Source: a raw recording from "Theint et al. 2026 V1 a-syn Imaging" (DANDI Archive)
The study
Lewy body dementias involve alpha-synuclein aggregates in cortical neurons and impaired visual perception. Thy1-jRGECO1a mice were injected in primary visual cortex (V1) with alpha-synuclein pre-formed fibrils, which seed aggregates, or a control solution, then imaged awake through a cranial window over the following months.

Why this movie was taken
It is one of many recordings, collected to compare spontaneous and visually evoked activity; it was not chosen for what it shows and may be uneventful. The mouse is awake and head-fixed before a black screen, 2 months after injection; which injection it got is not stated. Two-photon imaging of upper-layer V1. jRGECO1a, a red calcium indicator shown in grey, brightens when neurons and their processes fire; it does not report aggregates. Left: fluorescence. Right: same field, dF/F against each pixel's 30th percentile in this clip, 0% (black) to +98% (white), smoothed; faint flickering grain is photon noise. Pixels 1.1 µm. 150 frames, 0 to 59.6 s, 0.4 s apart, each averaging 4 raw frames (10 Hz), from raw frames 642-1241 of 3000. Rigidly aligned; motion in depth and bleaching not corrected. The view may be rotated or mirrored.

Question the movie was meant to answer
How does cortical alpha-synuclein pathology affect the spontaneous activity of V1 neurons? One clip of unknown treatment cannot answer this alone.

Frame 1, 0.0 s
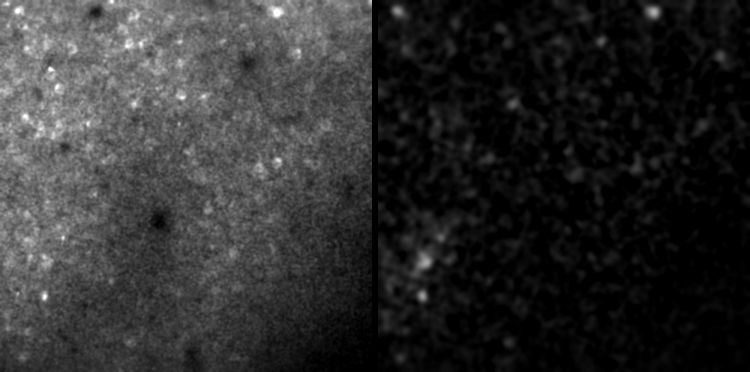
The tissue is upper-layer visual cortex of an awake mouse, where pyramidal neurons, the main excitatory cells expressing a Thy1-driven indicator, sit in a dense felt of dendrites and axons, the neuropil. When a neuron fires, calcium enters through voltage-gated channels and jRGECO1a brightens within tens of milliseconds. It then fades fast: in anaesthetised Thy1-jRGECO1a mice the signal halves in about 0.11–0.18 s after a visual response (PMC6181368), so each flash reports very recent spiking. Small bright somata, a few ring-like because the indicator is largely kept out of the nucleus, stand in the hazier neuropil; the round dark gaps are probably blood vessels crossing the plane.

With only a black screen ahead, V1 is driven mainly by recurrent circuits, thalamic input and arousal-related modulators. Fibril-seeded alpha-synuclein could alter this drive by disturbing synapses or excitability, but the treatment is unknown and aggregates are invisible here.

At this moment the network is mostly quiet, with sparse activity. Two somata near one edge are above their baselines, and across the field another soma is active beside a diffuse patch spanning tens of micrometres, which probably includes local dendrites or axons. Most other cells, including several with bright resting fluorescence, show little dF/F: their brightness probably reflects indicator content, some of it stored in lysosomes (PMC4846379), more than current firing. The dim corner yields too little signal to call silent.

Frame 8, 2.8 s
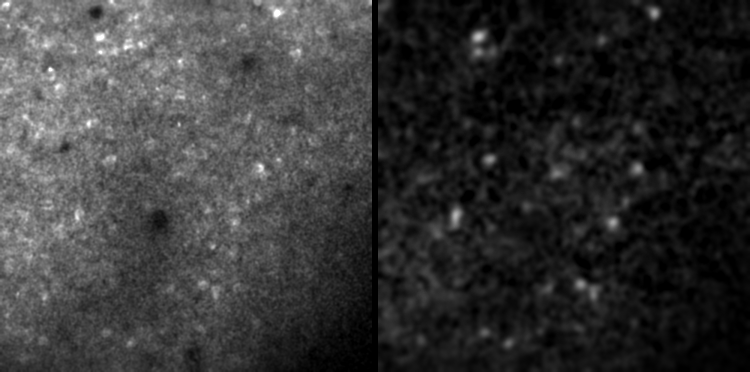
Different neurons take turns firing, so the network stays sparse while the active set turns over within a second or two. One soma flashes at 0.4 s, falls to about half by 0.8 s and stays moderately raised, as expected when calcium is pumped out after a brief burst and further spikes follow. Two others, one mid-field and one at the upper edge, peak at 1.2 s, and one at the far lower edge is active at 1.6 and 2.0 s and gone by 2.4 s. The strong edge soma noted earlier drops to near baseline by 2.0 s, then rises again from 2.4 s, probably a second burst. The diffuse patch halves by 0.4 s but strengthens again at 1.2–1.6 s, when somata within it fire, so local neurons and their processes are probably active together more than once.

By 2.8 s roughly ten scattered cells are active, including a close pair near a vessel, against neuropil raised mainly in the lower field. That could be a weak, shared rise in input, perhaps linked to arousal, but a small shift in depth could also lift the background and some cells. No synchronous burst sweeps the field.

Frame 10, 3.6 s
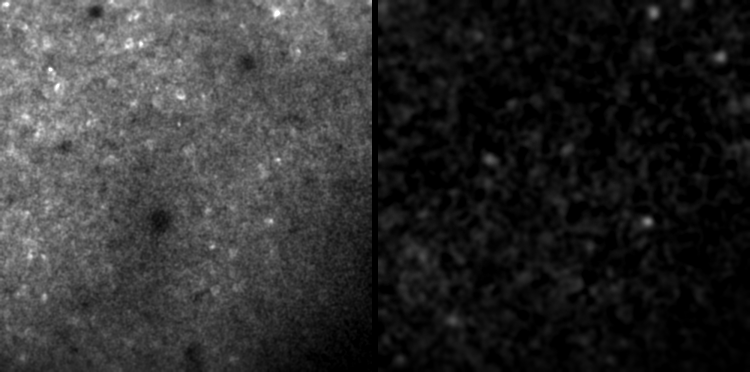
The brief rise in network activity ends, and the cortex returns to a few independently active neurons. By 3.2 s most cells active at 2.8 s, including the elongated one and the close pair, have lost much of their signal, and the neuropil dims with them. This fits a short shared input ending after only a few spikes per cell, with calcium then pumped out. The elongated cell's near-complete fall within 0.4 s is well within the speed known for Thy1-driven jRGECO1a, so it needs no further cause than an end to firing.

The decline is not uniform. One soma that was already active brightens further at 3.2 s before fading at 3.6 s, probably because it fired again. Another, toward the far edge, was raised for most of the clip so far, dips at 2.8 s and returns at 3.2 s, which suggests repeated low-rate spiking. A third appears only at 3.6 s. The strong edge soma weakens at 3.2 s and stays modestly raised. These separate time courses point to largely cell-specific firing on top of any shared drive.

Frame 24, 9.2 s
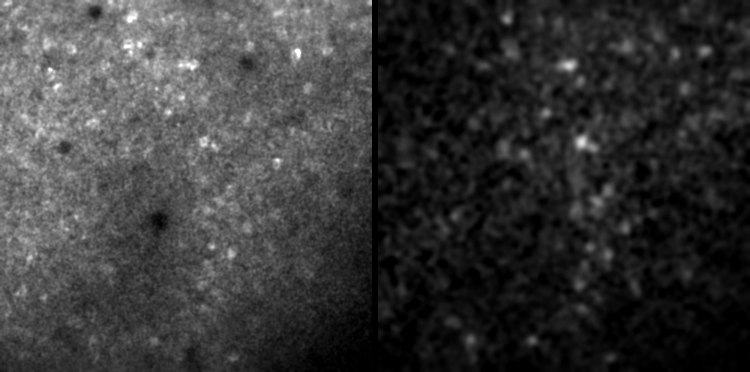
The network again alternates between sparse, cell-specific firing and a broader rise in activity. One soma brightens sharply at 4.4 s, clears by 5.2 s and fires again at 5.6–6.0 s, when a neighbour also peaks. Another, across the field, is strongly active at 6.4 s beside a fainter pair, and all three are near baseline by 7.2 s, as expected for brief bursts followed by calcium clearance. A ring-like mid-field soma peaks at 5.2 s, declines almost to baseline by 6.8 s and rises again at 7.2 s, so it fired in at least two episodes. A bright neuron beside an upper vessel builds up from 8.0 to 8.8 s, then weakens.

A loose band of cells and neuropil through mid-field is already raised at 8.8 s. By 9.2 s many cells are modestly active together, including adjacent pairs, and neuropil is up across the field, most strongly in the upper field on the far side. The local start fits synaptic input that begins in one group and spreads, or an arousal change acting on top of it; a small depth shift could contribute. Even here, most cells stay dim and only a few are strongly active.

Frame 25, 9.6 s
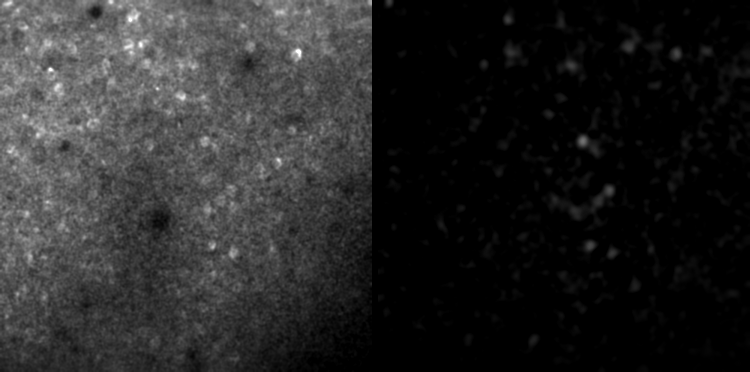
The broader rise at 9.2 s collapses within 0.4 s, leaving only a few neurons with calcium clearly above baseline. Mean fluorescence falls by 12%, the steepest drop of the clip so far, and the neuropil dims almost everywhere, as would follow if shared synaptic or arousal-related drive ended and dendrites and axons cleared their calcium. In Thy1-jRGECO1a mice the signal can halve in under 0.2 s (PMC6181368), so this speed is possible for calcium alone. Bright resting cells keep nearly all their contrast against the neuropil, which argues against a drop in illumination or a large loss of focus; a small depth change cannot be excluded.

Differences between cells are also informative. The adjacent bright pair in the upper field loses most of its signal, whereas the strongest mid-field soma falls by more than half but remains the most active cell, with its neighbour fainter. Several cells in the loose mid-field band also stay raised, now standing out as a short arc. Such persistence fits residual calcium after larger bursts, or a few further spikes, in a small subset of neurons.

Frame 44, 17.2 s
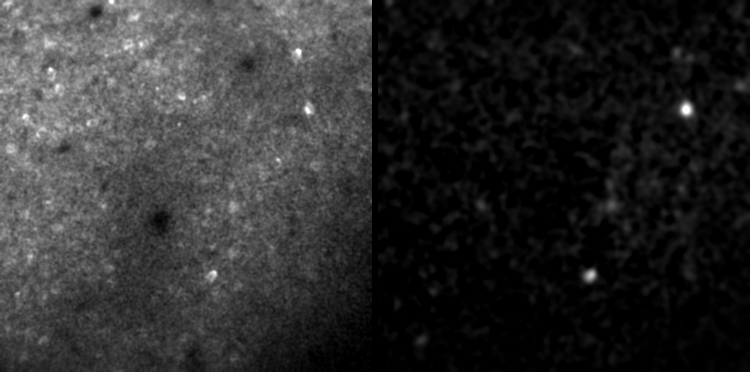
V1 settles into sparse firing in which a few cells burst strongly while most of the network stays near baseline. The bright neuron beside an upper vessel leads: it reaches the top of the dF/F scale at 10.0 s and stays strong through 11.2 s, longer than one transient should last, so it probably fired a train. It holds while the neuropil falls to a minimum at 10.4 s, so a general brightness change cannot explain it. A second, well-separated soma rises at 10.8 s and peaks at 11.2 s as the mid-field soma and the arc fade. Both are much weaker by 12.0 s, consistent with calcium clearance. The first is faint again at 13.6 and 16.4 s, so it may fire a few spikes repeatedly.

The neuropil rises slightly at 12.0 s without recruiting many somata, and cells on the other side of the field take over at 13.2–14.8 s. A lower-field soma, weakly active at 12.0 s, bursts at 16.8 s, and at 17.2 s a soma on the far side, modestly raised at 15.2–15.6 s, joins it at the top of the scale. Such large changes in single cells, with little change around them, are hard to attribute to depth shifts and probably reflect cell-specific bursts.

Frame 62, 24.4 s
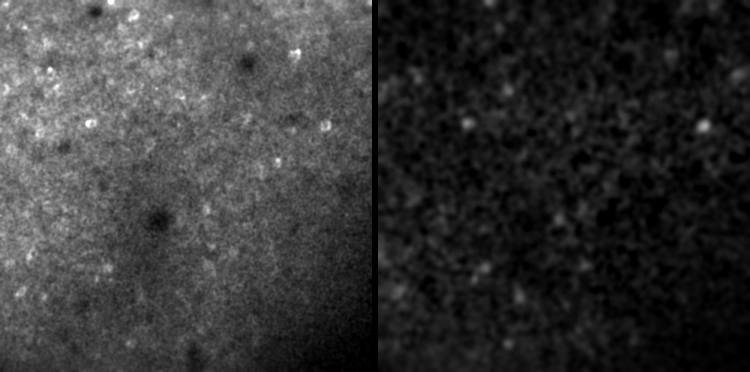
One neuron, below and to one side of the large central vessel, now fires strong repeated bursts while most of the network stays near baseline. It is faintly raised at 18.4 s, indistinct at 19.6 s, reaches the top of the dF/F scale at 20.8 s, falls by 22.0 s, peaks again at 23.2 s and is faint at 24.4 s. Near-complete clearance between peaks points to two separate bursts rather than one sustained transient. Two events are too few to call rhythmic, or abnormal.

The two somata active at 17.2 s are near baseline by 18.4 s. A mid-field cluster joins the first burst, with raised neuropil, but not the second, so any shared drive recruits different partners each time.

By 24.4 s two ring-like somata lead; one was faintly active at 23.2 s, the other newly so. The neuropil has risen field-wide again, probably from weak shared input, though a depth shift could contribute.

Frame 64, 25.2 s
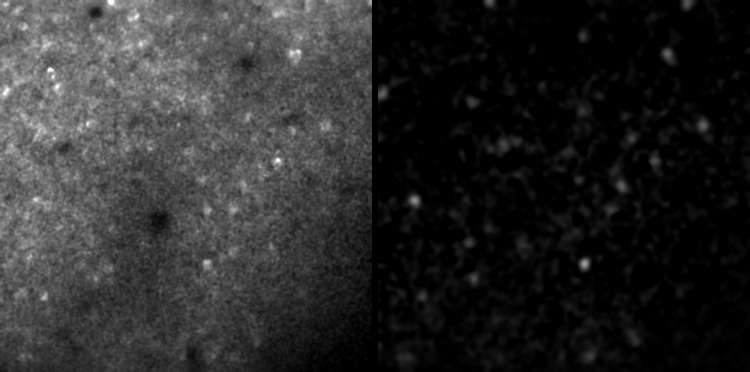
The raised network activity first recruits more neurons, then collapses, leaving a few cells active. At 24.8 s one of the two ring-like somata that led at 24.4 s brightens further while the other has faded, so their overlap did not reflect lasting co-firing. A close pair in the lower field, which includes the earlier double-burster, and several scattered somata strengthen as the neuropil begins to dim. This order could reflect diffuse synaptic input followed by spiking in the cells closest to threshold, though one sequence cannot establish it.

By 25.2 s the neuropil and most of these somata have dropped, the double-burster to baseline and the leading soma to a weak residue. Mean fluorescence falls by 7% in 0.4 s, which calcium clearance could achieve if shared drive stopped; a small depth change could add to it.

Against that fall, two other somata brighten. One, modestly raised at 24.8 s, strengthens; the other lies below the large vessel, on the opposite side from the double-burster, and is a different neuron. Their opposite course points to cell-specific spiking.

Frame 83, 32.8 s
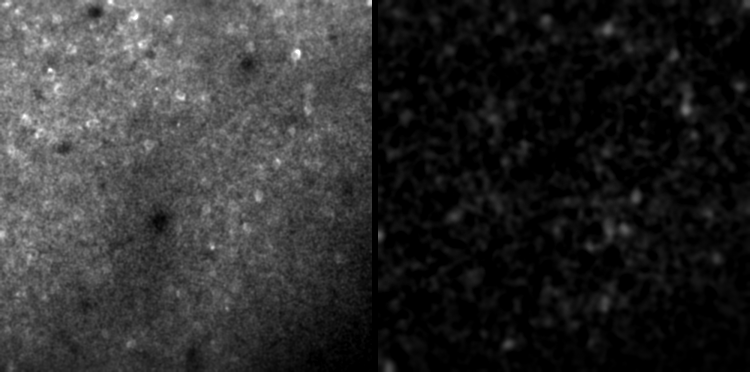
V1 drops into its quietest stretch so far, broken by bursts in single neurons, then partly reactivates as a weak, diffuse rise. An upper-edge soma cut by the frame peaks at 25.6–26.0 s and is down by 26.4 s, when the cells active at 25.2 s have also faded. Another upper-edge soma then stays raised from 26.4 to 28.4 s, is silent from 29.2 to 30.0 s and recovers modestly at 30.4 s, so it probably fired repeatedly.

The strongest event comes at the quietest moment. At 29.6 s the bright neuron beside an upper vessel jumps from baseline to the top of the dF/F scale and is still strong at 30.0 s, when the neuropil reaches its lowest level of the clip; it fades through 30.4 s. The earlier double-burster fires briefly with it at 29.6 s. Strong firing therefore does not need raised network activity.

By 31.6 s the neuropil has risen field-wide, yet just one soma is strongly active. It was modestly raised at 26.8–28.0 s and silent between, so these are probably separate bursts. At 32.8 s it is silent again, and weakly active cells are scattered over still-raised neuropil. Weak distributed spiking or a depth shift could explain the background.

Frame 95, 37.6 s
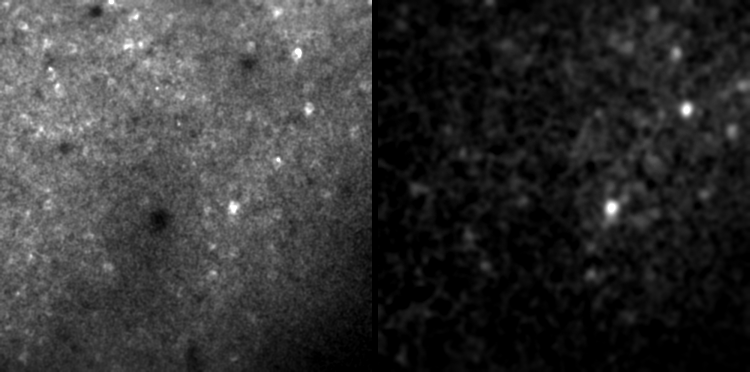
V1 passes activity between single neurons, each bursting strongly, and then one part of the field becomes active as a group. At 33.2 s a far-side soma, weakly raised at 32.8 s, bursts and is nearly gone by 33.6 s, while an upper-edge soma is briefly active. The bright neuron beside an upper vessel is modestly raised at 34.0–35.2 s, weak at 36.0 s, at the top of the dF/F scale at 36.8 s and still strong at 37.2 s. Its burst starts when the neuropil is low, so a field-wide brightness change cannot explain it. A soma at the opposite edge flares at 36.0 s and is gone by 36.8 s.

At 37.2 s a bright resting neuron on the far side of mid-field bursts too; high resting fluorescence does not mean a cell is silent. It falls by 37.6 s as two somata on either side of it reach the top of the scale; one is the cell that burst at 33.2 s, the other was weakly active at 36.0 s. The neuropil around these cells rises by more than 10% while most of the field rises by only a few percent. So local a rise points to regional synaptic or axonal input, which probably helped push these neighbours to fire in turn.

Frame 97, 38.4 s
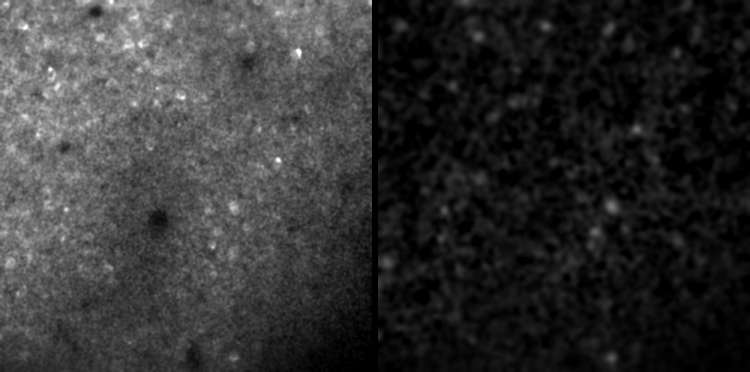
The two somata that burst together both stop firing strongly, and calcium clearance returns V1 to weak, scattered activity. Their decline begins in parallel at 38.0 s, each to a little over half, which fits bursts that ended at about the same time. By 38.4 s they differ: the soma nearer the large central vessel keeps a modest residue, while its partner is close to baseline. The first may have fired a few more spikes.

The bright resting neuron between them was already past its own burst when they peaked, and it stays modestly raised at 37.6–38.0 s before fading at 38.4 s. It therefore fired before or alongside its neighbours, not after them; that order fits shared local input, but one sequence cannot show that one cell drove the others. The raised neuropil around this group falls at 38.0 s, and by 38.4 s weak neuropil signal is spread over the whole field with a few faint upper-field somata. No strong new burst accompanies this, so weak distributed input and a small change in depth both remain possible.

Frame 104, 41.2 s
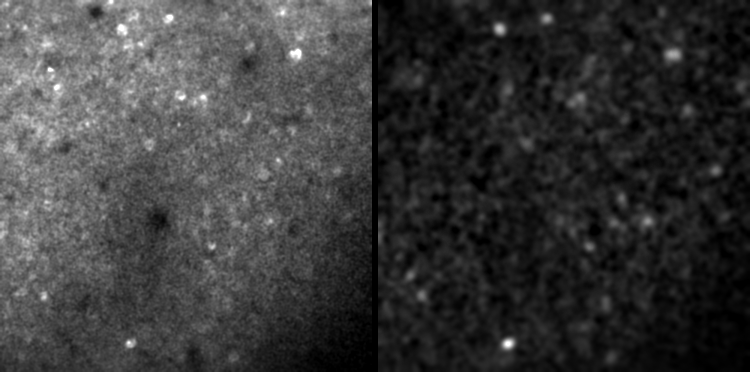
V1 passes through another very quiet spell, then becomes broadly active again, with some neurons firing before the field-wide rise. The residues of the last pair fade by 39.2 s, when a single soma on the far side of the field flares to near the top of the dF/F scale; it is at baseline by 40.0 s, consistent with a brief burst and rapid clearance. An upper-edge soma cut by the frame is moderately raised from 39.2 to 40.8 s.

At 40.0–40.4 s the neuropil is minimal, yet the bright neuron beside an upper vessel and a second soma near the upper edge are already raised, so a general brightness change cannot explain their onset. At 40.8 s the neuropil rises and a mid-field soma flares, fading by 41.2 s as a lower-field soma peaks and the second upper-edge cell strengthens. The signal beside the upper vessel weakens, then returns wider, with a second lobe in the raw fluorescence, probably an adjacent neuron joining.

Mean fluorescence climbs by 12% between 40.4 and 41.2 s, in all parts of the field but most in the lower half. Shared input probably recruits some of these cells. The resting cells keep their usual pattern, so any depth shift is small.

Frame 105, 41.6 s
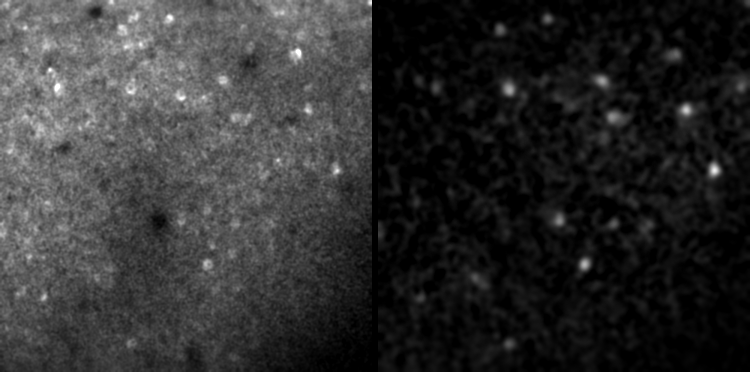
V1 hands activity from one set of neurons to another within 0.4 s while the diffuse background falls. The lower-field soma, the upper-edge cells and the pair beside an upper vessel all weaken, as expected if their bursts ended; such drops are within the speed known for Thy1-driven jRGECO1a. About seven other somata now lead, mostly in the upper and middle field. Two toward the far side were already weakly raised at 41.2 s and strengthen, which suggests continued spiking; several others were faint or indistinct then.

This is one of the larger groups of co-active cells so far, and their rise against dimming neuropil argues against a uniform brightness change. Shared input could have recruited them. Some newly bright cells appear as clear rings, as expected when calcium rises in a cytoplasm around a nucleus without indicator. Bright resting cells keep their contrast as the field dims by 6%, so there is little sign that the plane moved far enough to exchange one group for the other, although a small shift could alter individual cells.

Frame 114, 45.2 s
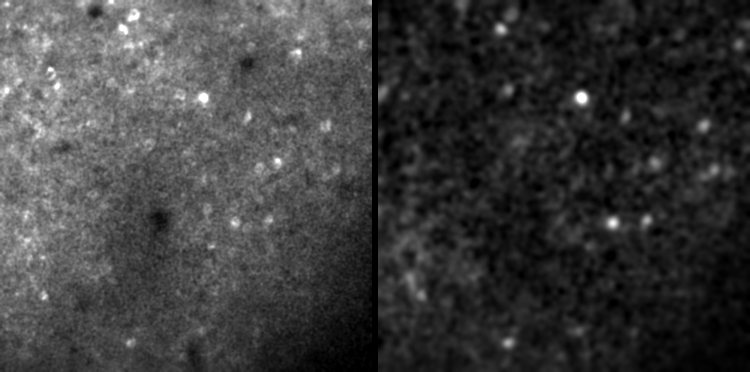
Strong firing peaks in a scattered group, thins to a few cells, then restarts in a partly new group. At 42.4 s about sixteen somata are clearly active, mostly in the upper field, the most so far. One upper-middle soma nears the top of the dF/F scale, and a far-side cell already active at 41.6 s strengthens, so it probably kept spiking. Both are much weaker by 42.8 s and near baseline by 43.2 s, consistent with brief bursts ending. An upper-edge soma cut by the frame stays raised from 43.2 to 44.0 s.

The bright resting neuron on the far side of mid-field, active at 42.4 s, bursts again alone at 44.4 s. At 44.8 s the first burster's neighbour, only moderately raised at 42.4 s, flares to the top of the scale and remains there at 45.2 s while the first stays quiet. These adjacent neurons therefore fire largely independently. The flare precedes the broader neuropil rise at 45.2 s, the largest so far and strongest in the lower field, so background brightening cannot explain it.

A mid-field pair is active together at 45.2 s, one member leading at 44.8 s. Shared input is possible; the resting cells also begin to change pattern at 44.8 s, so a depth shift could help expose them.

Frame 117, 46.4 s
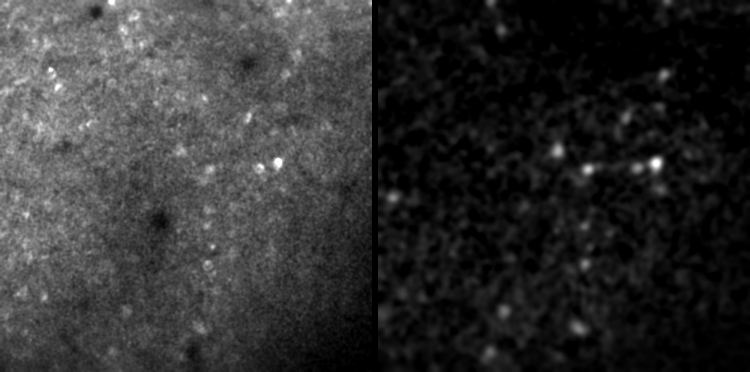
V1 passes strong firing to two more neurons, and one of them then probably bursts again. The two far-side somata, moderately raised at 45.2 s, reach the top of the dF/F scale at 45.6 s while the earlier flaring neuron drops by half and the mid-field pair is lost. Both weaken in parallel at 46.0 s, consistent with bursts ending together, so shared input may have driven them. The neuropil stays strongly raised in the lower field through 46.0 s, away from these cells, so several separate inputs are probably active.

By 46.4 s the two diverge: the outer soma is near baseline, whereas the inner one, the bright resting neuron that burst at 44.4 s, brightens again as its close neighbour and two cells nearer mid-field become active. A faint thread of signal runs along this row. It could be an active dendrite or axon, but one view cannot exclude noise or motion smear, and it does not show that these cells are connected.

These cells rise while the neuropil falls from its peak, against a uniform brightness change. However, the pattern of resting cells has begun to depart from that of the first 44 s, so the plane has probably shifted slightly and may explain part of the exchange.

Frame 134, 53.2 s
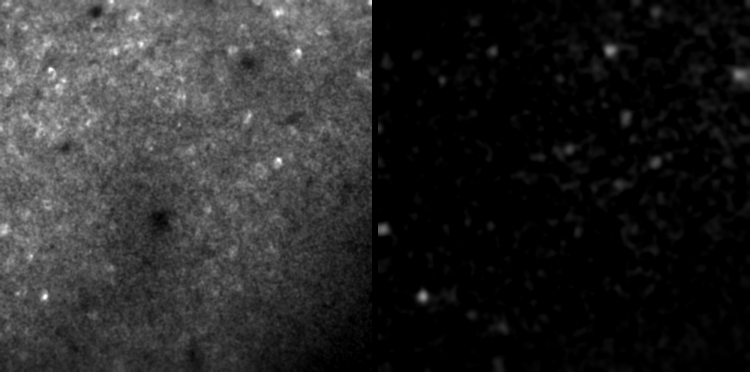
One neuron near the upper edge now fires far longer than its neighbours, the clearest sustained activity so far. This is the strong edge soma of the first seconds. It is raised at 47.6 s, near the top of the dF/F scale from 48.0 to 50.8 s, dips at 51.2 s, returns at 51.6–52.0 s and is near baseline by 53.2 s. A single jRGECO1a transient would fade far sooner, so it probably fired a long train or closely spaced bursts. The resting cells look different until about 51 s, some dimmer and some brighter, so the plane has probably shifted slightly. That could expose more of this soma, but its jump within 0.8 s and its dip and recovery need firing as well. One such event does not indicate hyperexcitability.

Other cells are active around it. A second soma, cut by the upper edge, is strong from 47.2 to 48.0 s. An adjacent pair at the field's edge fires at 48.4–48.8 s and fades by 49.6 s. A mid-field cell stays modestly raised through 52.8 s with little modulation, as a shifted plane would produce, whereas a lower-field soma waxes and wanes, probably with separate bursts. The diffuse rise at 51.6 s recruits few somata, so weak input or a depth shift both remain possible.

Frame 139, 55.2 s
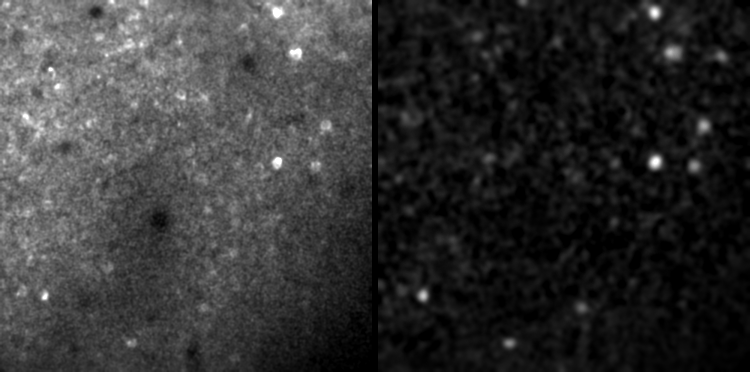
V1 goes quiet by 54.0 s, then recruits a scattered group of neurons over about a second. The same upper-edge neuron that fired the long train leads: it never quite returns to rest, is raised again by 54.0 s, while neuropil is minimal, and builds to a strong signal by 55.2 s. The bright resting neuron on the far side of mid-field follows, faint at 54.4 s, moderate at 54.8 s and near the top of the dF/F scale by 55.2 s. Such stepwise rises suggest continued spiking adding calcium faster than it is cleared.

The lower-field soma brightens at 53.6 s, nearly disappears at 54.4 s and returns by 55.2 s, again as separate bursts.

As the neuropil climbs, several cells join only at 55.2 s. Beside an upper vessel, the two-lobed signal seen at 41.2 s returns, strengthening the case for two adjacent neurons. Shared drive probably contributes, but two newly distinct ring-like somata could also reflect a depth shift.

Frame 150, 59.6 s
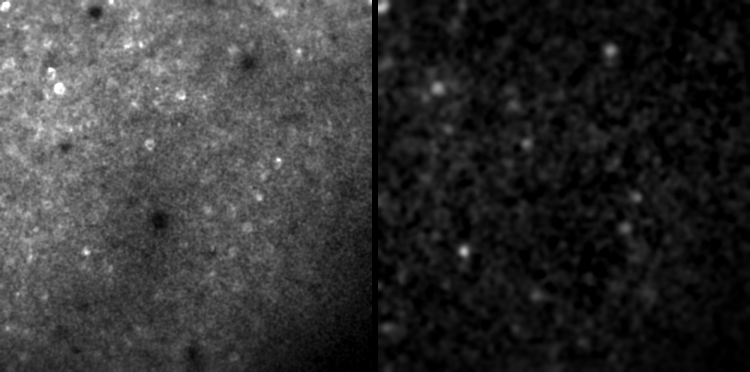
The upper-edge neuron keeps firing while V1 passes brief bursts among other cells. It is near the top of the dF/F scale at 56.4–56.8 s and again at 58.0 s, with partial falls at 55.6 and 57.2–57.6 s, and is at baseline by 59.6 s. That probably reflects a chain of closely spaced bursts. An upper-field soma joins from 55.6 to 56.4 s. The bright resting neuron on the far side of mid-field stays high at 55.6 s, fades by 56.4 s and returns to the top of the scale at 57.2 s with two close neighbours. The neuropil around them rises while the opposite side changes less, again suggesting regional input. A soma at the other edge flares at 57.6 s.

Three lower-field neurons within about 30 µm show cell-specific timing. One fires alone at 56.8 s; its neighbour, the double-burster of 20.8–23.6 s, is active from 58.0 to 59.2 s, joined by a third cell near 58.8 s, while the first is silent; the first fires again at 59.6 s. They may share input without firing in lockstep.

At 59.6 s weak activity reappears with raised neuropil; a depth shift may contribute. The clip ends without a field-wide synchronous burst among somata, but this neither identifies the treatment nor excludes an effect of it.

